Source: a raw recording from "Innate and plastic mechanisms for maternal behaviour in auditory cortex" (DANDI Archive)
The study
Mouse pups away from the nest emit ultrasonic distress calls, and virgin females can learn to retrieve them while co-housed with a mother and litter. The authors imaged calcium in excitatory or inhibitory neurons of female auditory cortex during tones, pup calls and tempo-morphed calls, to ask how much call sensitivity is innate and how experience and oxytocin shape it.

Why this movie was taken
It is one of many recordings collected to compare responses across calls and experience. It shows the left auditory cortex, in vivo, of a pup-experienced (co-housed) virgin C57BL/6 female. Two-photon imaging of a calcium indicator (type not recorded) in excitatory neurons; a cell brightens as calcium rises with firing. Prototypical calls (most common interval between syllables) and non-prototypical calls were played; the label suggests j8a (prototypical), j1a and j3a (non-prototypical). Sound times are not stored. One grey panel, 232 frames, about 0.26 s apart, 0 to 59.14 s on the clip clock, from raw frames 157-390 of 1220. Running mean of 3 frames (0.8 s), light smoothing, fixed contrast, enlarged 1.5-fold; no motion or bleaching correction. Scale unknown; the picture may be rotated or mirrored.

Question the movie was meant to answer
Do excitatory neurons in this field change in brightness while pup calls are played, and if so which cells and when?

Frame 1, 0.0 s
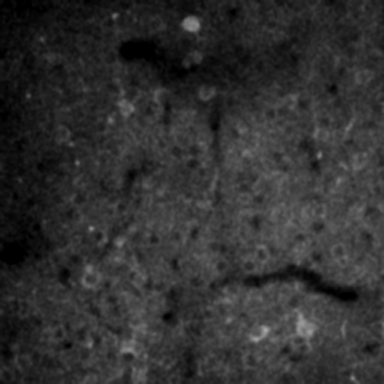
Excitatory neurons of the left auditory cortex lie here in a felt of their own dendrites and axons, probably in layer 2/3. When such a cell spikes, voltage-gated channels admit calcium, the indicator brightens within a fraction of a second, and the signal then decays over a second or so as calcium is pumped out. Neurons in this region receive auditory thalamic and intracortical input, while local inhibition generally keeps firing sparse. The recording asks whether pup calls with typical or altered syllable timing drive these cells in a female experienced with pups.

At this moment most somata are dim, many showing as faint rings around dark nuclei, as expected of an indicator largely excluded from the nucleus. The diffuse glow between them is neuropil, and blood vessels cut through it as unlabelled dark channels. Two cells below the long vessel are brighter, but one frame cannot separate recent firing from high expression. The evenly filled round cell beside the upper vessel has no dark nucleus; it may be overloaded with indicator or unhealthy, so its brightness alone is weak evidence of activity. The field looks mostly quiet, with no obvious population-wide activation, although sound times are unknown and this cannot be called a silent baseline.

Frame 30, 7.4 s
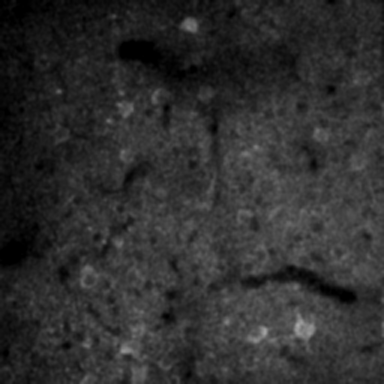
Activity stays sparse, but one neuron fires repeatedly and a few others rise near it in time. The neuron left of the upper vessel brightens three times, peaking near 1.0, 2.8 and 5.6 s, each rise weaker than the last, as expected of repeated short bursts rather than one. The neuron left of centre and the upper round cell also rise modestly, near 1.2 and 1.5 s, and the faint paired soma at the upper vessel's lower edge peaks at 3.1 s. Because the tissue barely moves here, that soma's later fading is better read as calcium clearance than as lost focus. The loose timing could reflect weak shared input or chance.

Processes above the long vessel flash too. One spot peaks near 3.6 s and fades; at 6.1 s a punctum and separate neurite segments are bright, then gone by 7.4 s. They are probably dendrites or axons calcium-loaded by spikes, the punctum perhaps a process crossing the plane, but a shared parent neuron is unproven.

The two cells below the long vessel stay bright throughout, favouring high baseline signal over one recent burst. No call response can be assigned.

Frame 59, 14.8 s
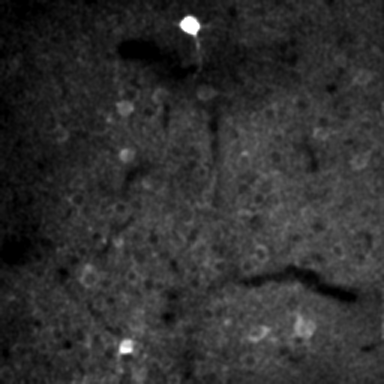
Three neurons fire strongly within about 2 s, following a brief field-wide flicker of neurites. That flicker peaks at 8.4-8.7 s, when neurite segments and puncta light at many distant sites and the neuron left of centre rises weakly; most fade by 10.0 s. Many sites together suggest shared input, although a few neurons with wide arbors could supply them. This is the first coordinated activity seen here.

The lower-edge cell is dim at 11.5 s, very bright by 12.0 s and still bright at 14.8 s, which suggests a burst with slow calcium clearance or continued firing. A punctum at left follows by 12.0 s, and the neuron left of centre rises from 12.3 s with a distant punctum, peaking near 14 s. These onsets lie within about 0.6 s, so a common trigger is possible. The upper round cell fires later, rising from 13.6 s and saturating the display by 14.3 s, with a thin process descending from it; spikes probably spread into this dendrite. Its rim leads its centre during the rise, so indicator occupies both cytoplasm and nucleus. This corrects my earlier doubt: that cell is clearly responsive. The two cells below the long vessel show no comparable rise, and call-driven firing remains untestable without sound times.

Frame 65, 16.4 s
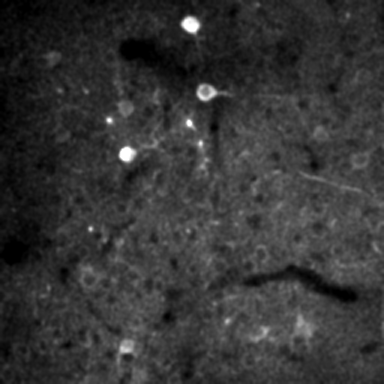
Several neurons and processes now become active almost together, the strongest coordinated firing so far. Between 15.9 and 16.4 s, the neuron left of centre, which fired near 14 s, and the ring-shaped cell beneath the upper vessel both brighten steeply. A process beside each soma lights up too, as expected if spikes open calcium channels in dendrites, though a thin axon is possible. A chain of puncta between these cells and a long neurite on the right rise at about the same time.

Two puncta on the left began earlier, from about 15.1 s, and the neuron left of the upper vessel rises from 15.4 to 15.9 s, so recruitment is not perfectly simultaneous. Meanwhile the lower-edge cell fades and the upper round cell stays bright while its dendrite dims, consistent with faster calcium clearance in a thin process.

The near-coincidence suggests shared input, possibly a call but equally a spontaneous cortical event. The field hardly moves here, so refocusing does not explain these large somatic rises.

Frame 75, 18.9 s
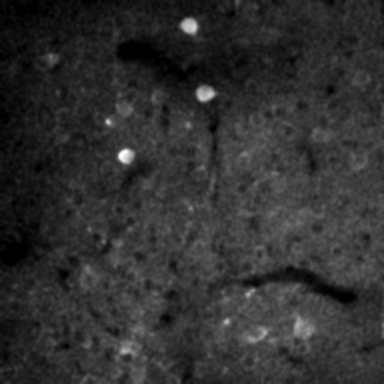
The coordinated burst is ending, and calcium clears from thin processes well before cell bodies. The long neurite on the right is gone by 16.9 s; the process of the neuron left of centre fades by 17.7 s and the stub of the ring-shaped cell by 18.9 s, yet both somata stay bright while dimming. A thin process has more membrane per volume, so pumps probably empty it faster; the large soma lags, with slow indicator kinetics adding to the tail.

At 16.9 s the left neuron's process can be followed almost to the brighter punctum beside the ring-shaped cell. That punctum may therefore be part of its dendrite rather than a separate cell's, though the two could simply cross.

The ring-shaped cell brightens until about 17 s, then its rim dims faster than its centre, which is the brighter of the two by 18.7 s. Slower loss of signal from the nucleus fits this; a slight focus shift may add. One neuron runs against the decline: the cell left of the upper vessel brightens again from 16.4 s to its strongest so far at 17.9 s, so it probably fires again, after the main event. The trigger remains unknown.

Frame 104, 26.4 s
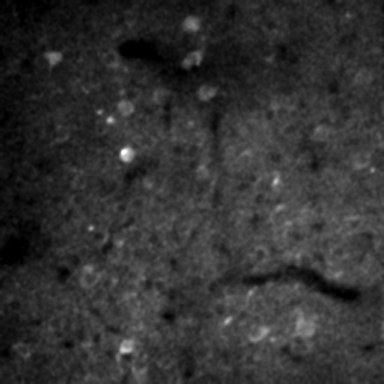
Another coordinated event recruits only part of the earlier group, after one neuron re-fires alone. The neuron left of centre first brightens by itself from 20.0 to 20.7 s. From 21.5 s it rises again with the lower-edge cell, the neuron left of the upper vessel and many puncta and fine neurites, including a set around the right-hand bright cell and a process beside the right end of the long vessel; the event peaks near 22 s. The ring-shaped cell and the upper round cell simply keep dimming, so shared input, if that is the cause, did not drive them strongly again.

The left neuron's process reappears pointing toward the punctum near the ring-shaped cell, and both flare together, strengthening the idea that they are one dendrite. The process is dark by 23.8 s while its soma stays bright. The somatic tails here last several seconds, longer than I first suggested; heavy calcium buffering by the indicator or continued firing could explain that.

With the tissue nearly still, the neuron left of the upper vessel brightens again from 24.6 to 26.1 s, and a cell at that vessel's lower edge joins by 25.9 s. Both probably fired. A call response remains untestable.

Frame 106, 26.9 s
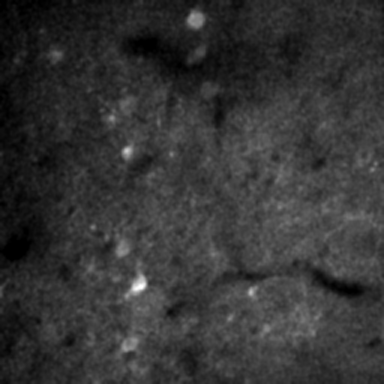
The tissue itself moves here, so most of this change is a new slice of cortex entering focus rather than new firing. Within half a second the whole field slides together, the long vessel changes outline, and many ring-shaped somata, including the two bright cells below that vessel, lose their outlines. The neuron left of centre shrinks to a crescent while the upper round cell grows larger and crisper, as expected if the plane now cuts them at different depths. The animal probably moved, shifting the brain under the objective.

A very bright neuron with two stubby processes appears above the lower-edge cell, with a dimmer soma just above it. Either could have just fired, but a cell already loaded with calcium at the new depth would look the same.

The neuron left of the upper vessel dims within 0.5 s, somewhat faster than after its earlier peaks. Displacement probably adds to ordinary calcium clearance, but its brightening came before the movement and still reads as firing.

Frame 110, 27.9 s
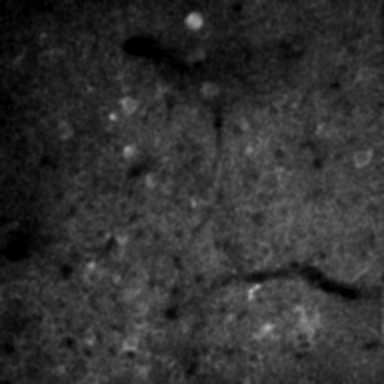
The brain settles back toward its earlier depth, so the main change is again tissue movement, not firing. Between 27.4 and 27.6 s the very bright neuron above the lower-edge cell vanishes with its stubby processes. Calcium clearance cannot do this in one frame, when somata here have dimmed over seconds. That cell probably lies above or below the usual plane, and the displacement was brief, perhaps prolonged by the 3-frame averaging. Whether it had just fired cannot be told.

Familiar anatomy returns at the same step: the long vessel regains its continuous outline, a thin capillary descends from the upper vessel, and ring-shaped cells reappear beneath that vessel and near the right edge. The two bright cells below the long vessel also recover, which is refocusing. A hooked neurite just beneath that vessel is a possible exception: by 27.9 s it is brighter than before the movement, as it was briefly near 18.9 s in a still field, so it may be active as well as refocused.

The neuron left of centre is rounder again but only moderately bright, consistent with residual calcium from its event near 22 s. The upper round cell remains bright throughout. No new somatic burst is convincing here.

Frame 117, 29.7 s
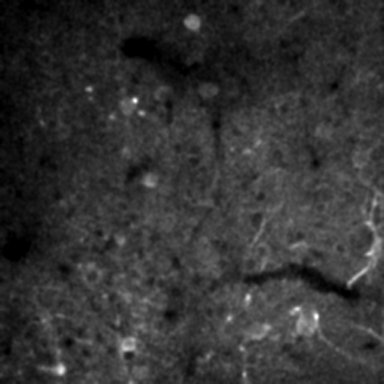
Another coordinated event begins here, this time mostly in neurites. Between 28.7 and 29.2 s, a branching process above the right end of the long vessel goes from one faint segment to a bright, continuous branch. Its parent soma is not evident in this plane; it is probably a dendrite loaded with calcium by spikes or strong synaptic input. Puncta capping the right-hand bright cell, thin processes leaving its flank and a segment of the same branch also lit near 22 s, so one neuron with a wide arbor, or a recurring small group, may account for much of this. A soma near the lower left, with a short process, brightens progressively to 29.7 s, as does one just below the small dark vessel left of centre, while the lower-edge cell rises too.

The plane also shifts slightly: the long vessel loses its left end. The neuron left of centre, just above the small vessel, fades steadily over the interval, which fits continuing clearance. Refocusing may reveal some neurites, but hardly explains the progressive somatic rises. Shared input is likely; a call, spontaneous activity or arousal linked to the recent movement could supply it.

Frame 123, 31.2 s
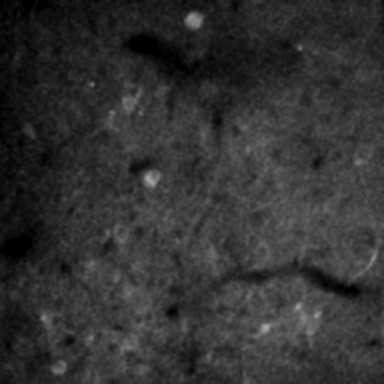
The neurite-rich event ends, and its calcium clears fastest from the finest neurites. The short neurites above the middle of the long vessel are nearly gone by 30.2 s. The branching process beside that vessel then loses its upper branches by about 30.5 s, leaving a fading thin arc at 31.2 s, consistent with pumps clearing thin processes quickly. The lower-left soma also dims and loses its short process, ending as a faint ring around a dark nucleus, while the lower-edge cell fades into the neuropil.

These somata lose most of their signal by 30.7 s, about a second after their peak and before the brain moves, so clearance explains most of the decline. From 31.0 s the whole field then slides and blurs, as it did near 27 s but less far. The dimming of the right-hand cell below the vessel and the altered puncta near the upper vessel at 31.2 s are therefore largely displacement.

Against this trend, the neuron below the small vessel fades until 30.5 s, then brightens by 30.7 s and stays bright. It may have fired again, but its sharper ring also fits refocusing. No call response can be assigned.

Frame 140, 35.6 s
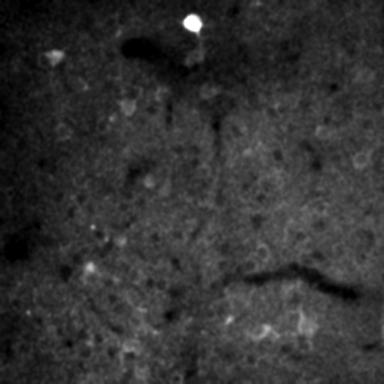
A brief scattered event comes first, then one neuron fires strongly on its own, and finally two cells near the upper vessel brighten almost together. At 32.8 s a compact body capping a ring-shaped cell at left flares, with a neurite at the right edge, a punctum on the long vessel's upper border and many weaker sites across the field, suggesting shared input. The neurite is nearly gone by 33.3 s, while the capping body, a neighbouring soma or thick dendrite, decays over about 3 s. The neuron below the small vessel climbs from 32.3 s to its brightest at 33.8 s and fades by about 35 s, consistent with a burst, though slight lateral drift may contribute.

The upper round cell then rises from 34.6 s and saturates the display by 35.3 s, which suggests repeated spikes adding calcium faster than it is cleared. Its descending process lights again, supporting the view that this is its own dendrite invaded by spikes. At 34.8 s its centre is slightly darker than its rim, as in its first flare. The neuron left of the upper vessel rises over the same second; shared input or chance could explain the pairing.

The lower-left soma has faded by 32.0 s, helped by refocusing as the brain settles. No call response can be assigned.

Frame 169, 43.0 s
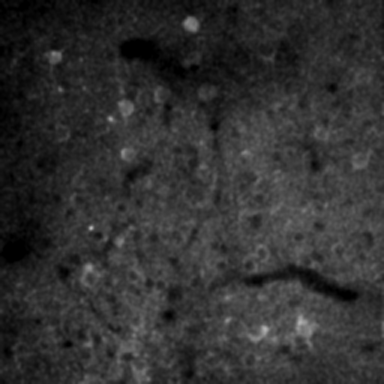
A modest coordinated event opens this interval, then the population falls back towards sparse activity. Between 35.8 and 36.6 s the cell at the upper vessel's lower edge, the neuron left of that vessel and the lower-edge cell all rise, with puncta and short neurites around the lower-edge cell, suggesting shared input to a subset. The lower-edge cell has largely faded by 39.4 s.

The upper round cell clears its large calcium load slowly. Its descending dendrite has faded by 36.9 s, but its soma dims gradually and remains visible at 43.0 s. Without a second flare, this is probably extrusion working against calcium buffered by the indicator, perhaps with some continued firing; the saturated peak prevents measurement of a decay rate.

Isolated puncta and short neurites flash at separate sites between 36.9 and 40.5 s, without a field-wide event. The neuron left of the upper vessel dims by 38.1 s and is barely visible until it returns by 43.0 s. The neuron left of centre, just above the small vessel, brightens again by then too, with two puncta nearby. Shared input may link them, in a field that is almost still. A call response still cannot be assigned.

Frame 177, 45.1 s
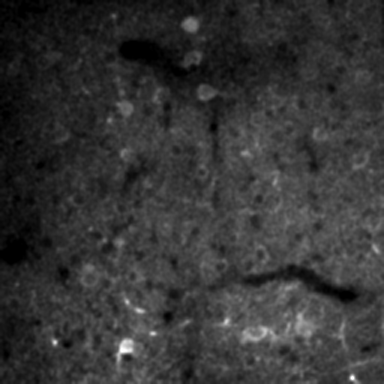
Another coordinated event builds here, first in the lower part of the field. The lower-edge cell, faint until 44.3 s, brightens at 44.8 s and is intensely bright at 45.1 s with a short process descending from it, consistent with a burst of spikes also raising calcium in a dendrite. Over the same half second, puncta and a curved neurite near that cell light up, as do a branching process beyond the right-hand bright cell and a punctum with a thin neurite near the lower right edge. Such scattered sites probably belong to several neurons sharing input.

A smaller event came first: a punctum right of the capillary peaked near 43.8-44.0 s, with faint neurites to its right, and had largely faded by 44.8 s.

The left-hand cell below the long vessel brightens into a full ring, and two somata near the upper vessel begin to rise at 45.1 s. The tissue is almost motionless, so calcium entry into these cells, or into neurites overlying them, is likelier than refocusing. The two somata that brightened at 43.0 s soon faded, so they were not the start of this recruitment. A call trigger remains untestable.

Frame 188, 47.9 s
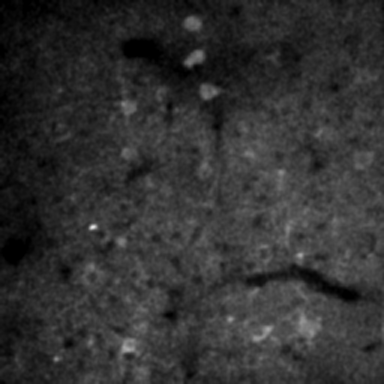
The coordinated event spreads to the upper field, then ends. By 45.6 s the ring-shaped cell beneath the upper vessel and the cell at that vessel's lower edge both brighten steeply, about half a second after the lower-edge cell, each with a process extending from the soma, consistent with spikes raising calcium in dendrites. The event therefore spans the field. The upper round cell does not join, so recruitment is selective.

In the ring-shaped cell, rim and dark centre rise together and both peak at 45.8 s; the rim then dims faster, so the two are nearly equal by 46.6 s. The dark nucleus disappears because its signal falls more slowly, not because it keeps gaining calcium. Calcium crosses the nuclear envelope without measurable delay in hippocampal neurons [PMC1950097], so slower loss from the nucleus, or cytoplasm above and below it, may explain this in a field that is almost still.

Clearance follows the earlier pattern: the lower curved neurite peaks at 45.6 s and is nearly gone by 46.6 s, while somata dim over about 2 s. A punctum at left brightens separately by 47.1 s, probably in another neuron's process. A call trigger remains untestable.

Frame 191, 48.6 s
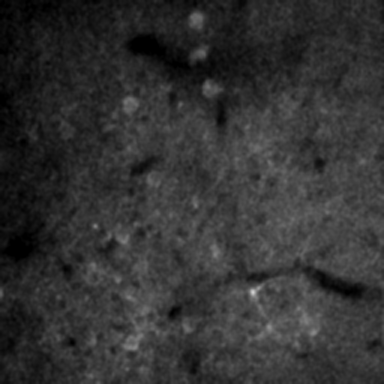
A branching neurite just beneath the long vessel takes up calcium while the cortex shifts through the focal plane. Its node brightens clearly at 48.1 s, when the vessel still has nearly its earlier outline, so this onset is probably real activity: spikes invading a dendrite, or strong local synaptic input. The same spot brightened near 18.9 s in a still field, which supports this.

By 48.6 s one arm follows the vessel's lower edge and another descends to a punctum where the left-hand bright cell lay. These arms emerge as the vessel thins and the field slides, so refocusing probably reveals them; their sequence cannot be read as calcium spreading along the dendrite. The descending arm may belong to the left-hand cell, but a crossing process is equally possible.

Both bright cells below the vessel lose their shapes, the neuron left of centre disappears from its place above the small vessel, and a ring-shaped cell above the long vessel sharpens, then vanishes by 48.6 s. These losses mostly reflect tissue movement, not silencing. No new population event or call response can be assigned.

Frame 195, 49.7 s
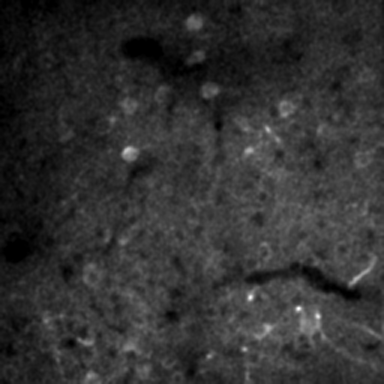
Another coordinated event probably builds here while the cortex returns toward its earlier depth. A neurite beside the right end of the long vessel appears faintly by 48.9 s and brightens in each frame, as do two puncta capping the right-hand bright cell and a thin process curving away from it. The same set lit near 22 and 29.7 s, so one neuron or a fixed small group is probably recruited again. They keep rising from 49.4 to 49.7 s, when the vessel outline is nearly steady, so calcium entry is likelier than refocusing alone.

A soma right of the capillary also emerges by 48.9 s, with fine processes below it. It keeps brightening as the brain settles, so it is probably firing rather than only passing through focus.

The neuron left of centre is absent at 49.2 s, visible at 49.4 s and bright by 49.7 s. It may have fired, but the small vessel beneath it also changes shape, and its return supports reading the earlier disappearance as movement. Faint rings reappearing above the long vessel likewise suggest refocusing.

The branching neurite beneath the vessel loses its arms by 49.2 s, mostly from movement. A call trigger remains untestable.

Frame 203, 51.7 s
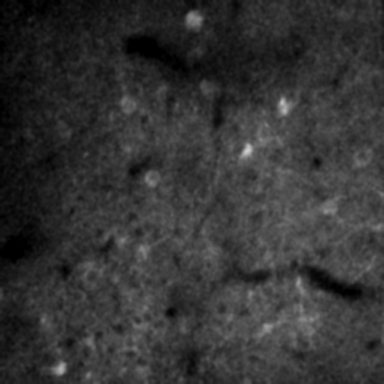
The coordinated event peaks and ends, and two neurons right of the capillary take part strongly. In the lower one only a spot is visible at 49.7 s; by 49.9 s a bright cap, a ring-shaped soma and a descending process appear, and by 50.4-50.9 s the cap is intense and neurites leave both sides. With the long vessel nearly steady until then, a burst of spikes raising calcium in soma and dendrites is likely. The cap may be a thick dendrite base or an overlapping cell. The second soma, nearer the upper vessel and also capped on one side, has been bright since about 49 s and strengthens to 51.7 s; shared input could link the two.

The neurite beside the long vessel and the puncta capping the right-hand bright cell are strong near 49.9 s. The neurite fades by 50.9 s, as expected if calcium clears quickly from thin processes.

From 51.5 s the vessel thins and breaks, so the plane is shifting again. The lower active cell's loss of its ring by 51.7 s may be refocusing, clearance or both. The neurite below the vessel returns with this shift, supporting depth as the reason its arms came and went. The newly bright lower-left soma remains ambiguous, and a call trigger untestable.

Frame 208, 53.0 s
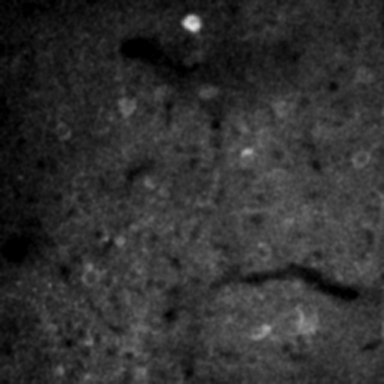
The cortex settles back toward its earlier depth, and against that movement the upper round cell probably fires again. Its soma brightens step by step, slowly at first and clearly from 52.2 s, and is bright but not yet fully saturated at 53.0 s. The rise continues after the long vessel has regained its continuous outline at 52.5 s, so calcium entering with repeated spikes is likelier than refocusing alone. Its descending dendrite does not clearly light up in this interval.

The neurite beneath the long vessel and a soma with processes left of that vessel vanish by 52.5 s, while a ring-shaped cell above the vessel reappears; these changes fit refocusing. The lower-left soma fades on the same schedule, so its earlier brightness probably owed much to depth.

The capped neuron right of the capillary regains its cap, but only a faint glow lies beneath. Because the plane has largely returned, its missing bright ring probably reflects calcium clearance too. Its neighbour nearer the upper vessel dims over the same second. No call response can be assigned.

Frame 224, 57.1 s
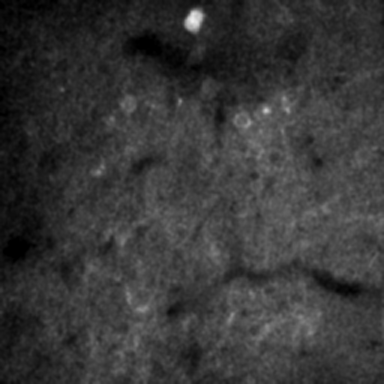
The upper round cell completes a strong burst, and calcium also rises in its descending dendrite. By 53.8 s the soma saturates the display and the dendrite is bright. The dendrite has faded by 55.0 s while the soma stays saturated, again fitting faster clearance from thin processes.

The neuron at the upper vessel's lower edge brightens from 53.8 s, peaks near 55.0 s and then dims. Its peak follows the dendrite's fading, so it is probably firing itself. The neuron left of the upper vessel also rises twice, near 54.5 and 56 s; these two and the upper round cell were likewise active near 36 s. Neurites flash near the upper right and lower right by 53.8 s, and another above the long vessel at 55.0 s, suggesting loosely timed, scattered activity. The capped neuron right of the capillary dims steadily, consistent with clearance.

The curved neurite above the lower-edge cell, active near 45 s, lights again by 56.3 s, before any shift, favouring real activity. By 57.1 s the long vessel thins and familiar somata blur, and the upper round cell itself dips briefly, so the new ring-shaped cell and puncta right of the capillary may reflect another depth, recent firing or both. A call trigger remains untestable.

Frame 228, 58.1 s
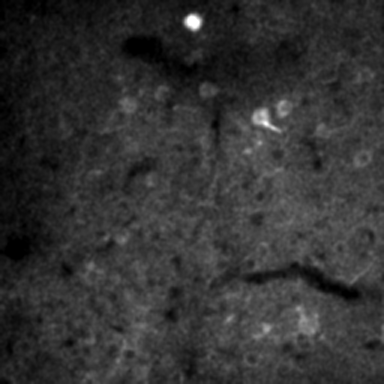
Two neighbouring neurons right of the capillary probably fire almost together as the cortex settles back toward its earlier depth. By 57.3 s one shows a bright cap, a ring-shaped soma and a thin process, while the adjacent soma brightens too. The displacement here closely matches that near 27 s, when neither cell was bright, so a new depth alone does not explain them; both also stay bright as the vessel recovers. The process strengthens through 57.9 s, consistent with spikes raising calcium in a dendrite, though a plane cutting it more squarely would also brighten it. Shared input could link the pair. The capped cell is not the one active near 50 s, which lies farther from the upper vessel; its neighbour, however, is the soma that was bright from 49 to 52 s.

The ring-shaped cell beside the capillary vanishes by 57.9 s as the vessel recovers, supporting depth as the reason it appeared. The punctum next to it was probably the first sign of the capped neuron's activity.

The lower-left neurite fades by 57.6 s, from clearance, refocusing or both. The upper round cell regains most of its brightness after its dip. A call trigger remains untestable.

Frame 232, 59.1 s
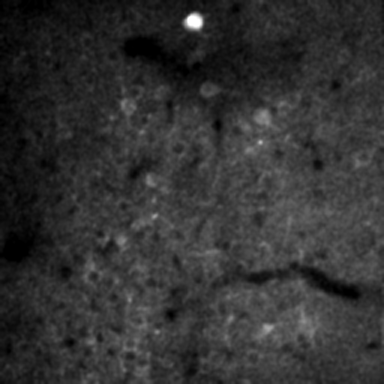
The paired activity right of the capillary subsides, and calcium again clears first from the thin process. The process dims by 58.6 s and is nearly gone by 58.9 s, while its soma fades more slowly, with rim and centre reaching similar brightness as both dim. The dark nucleus therefore disappears without a late rise of its own; slower loss of nuclear signal could explain this, as in the ring-shaped cell near 46 s. The adjacent soma dims over the same period. The long vessel stays nearly steady, favouring clearance, but the right-edge ring and the right-hand cell below that vessel blur by 59.1 s, so slight depth drift probably adds to the losses.

A short neurite below the pair brightens at 58.4 s, stays bright to 58.9 s, then shrinks to a punctum; its later peak suggests separate activity. New puncta left of centre and a faint neurite above the long vessel appear only at the end, so they remain ambiguous.

The upper round cell stays close to saturation. The clip thus shows sparse firing and brief selective coordination, but without sound times no cell can be called call-responsive.

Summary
Excitatory auditory cortical neurons receive thalamic and intracortical input; spikes admit calcium, the indicator brightens, and extrusion then returns it to baseline. Here most somata stayed dim while a minority fired. The neuron left of the upper vessel fired most often, with many separate rises from 1 to 56 s. Brief coordinated events came near 8.4, 16.4, 22, 29.7, 32.8, 45.3 and 50 s, with looser groupings near 12 and 36 s, each involving different, partly overlapping cells and neurites. The upper round cell flared to display saturation from about 14, 35 and 53.5 s, the last time almost to the end, with a dip at 57.1 s. Its descending dendrite lit with each flare and cleared while the soma stayed bright. Two neighbours right of the capillary rose together near 57-58 s. The cortex repeatedly moved through the focal plane, notably near 27, 31, 49, 52 and 57 s, so some apparent activity was another depth. The neuron left of centre is the soma just above the small vessel; it was still bright at 26.4 s, faded by about 29 s and brightened again near 50 s.

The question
The movie answers this partly: it shows that excitatory neurons change brightness, and which and when, but not whether calls drive them. The best evidence comes from large rises in a still field: the lower-edge cell at 12 and 45 s, the neuron left of centre and the ring-shaped cell beneath the upper vessel near 16 s, the latter again at 45.6 s, and the upper round cell at 14, 35 and 53 s. Without sound times, neither call-evoked nor spontaneous firing can be assigned, and prototypical and altered calls cannot be compared. Matching stimulus times, motion correction and repeated trials would be needed.

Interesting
1. The upper round cell's three flares began about 20 s apart, and the first two took several seconds to decay. In another recording of the same field, during tempo-morphed calls, it again flared for seconds, from about 26.5 and 45 s, with weaker rises between, so long flares are a property of this cell across recordings. This could be bursting, a repeated stimulus, or abnormal calcium handling: its nucleus carries indicator, and nucleus-filled GCaMP neurons can respond abnormally [PMC9699699], though the indicator here is unknown. The flares are certain, strict regularity is not. Test with the full recordings, stimulus times and targeted electrical recording.

2. Coordinated events recruited changing subsets: the ring-shaped cell joined near 16 and 45.6 s but not at 22 s. One set of neurites, capping the right-hand bright cell and crossing beyond the long vessel, lit at 22, 29.7 and 50 s in almost the same pattern, so one neuron's arbor may contribute many of the scattered sites. Shared input may be gated by inhibition or arousal. I am moderately confident in selectivity, less in cause. Test with motion-corrected correlations against shuffled data, pupil and movement tracking, and recordings in silence.

3. In the ring-shaped cell near 46 s, rim and nucleus brightened together but the nucleus faded more slowly. Nuclear calcium can drive transcription and crosses the nuclear envelope without measurable delay in hippocampal neurons [PMC1950097], so slower nuclear clearance is a reasonable guess, with out-of-focus cytoplasm the main alternative. Confidence is low. Test with fast volumetric imaging of nucleus- and cytosol-targeted indicators.

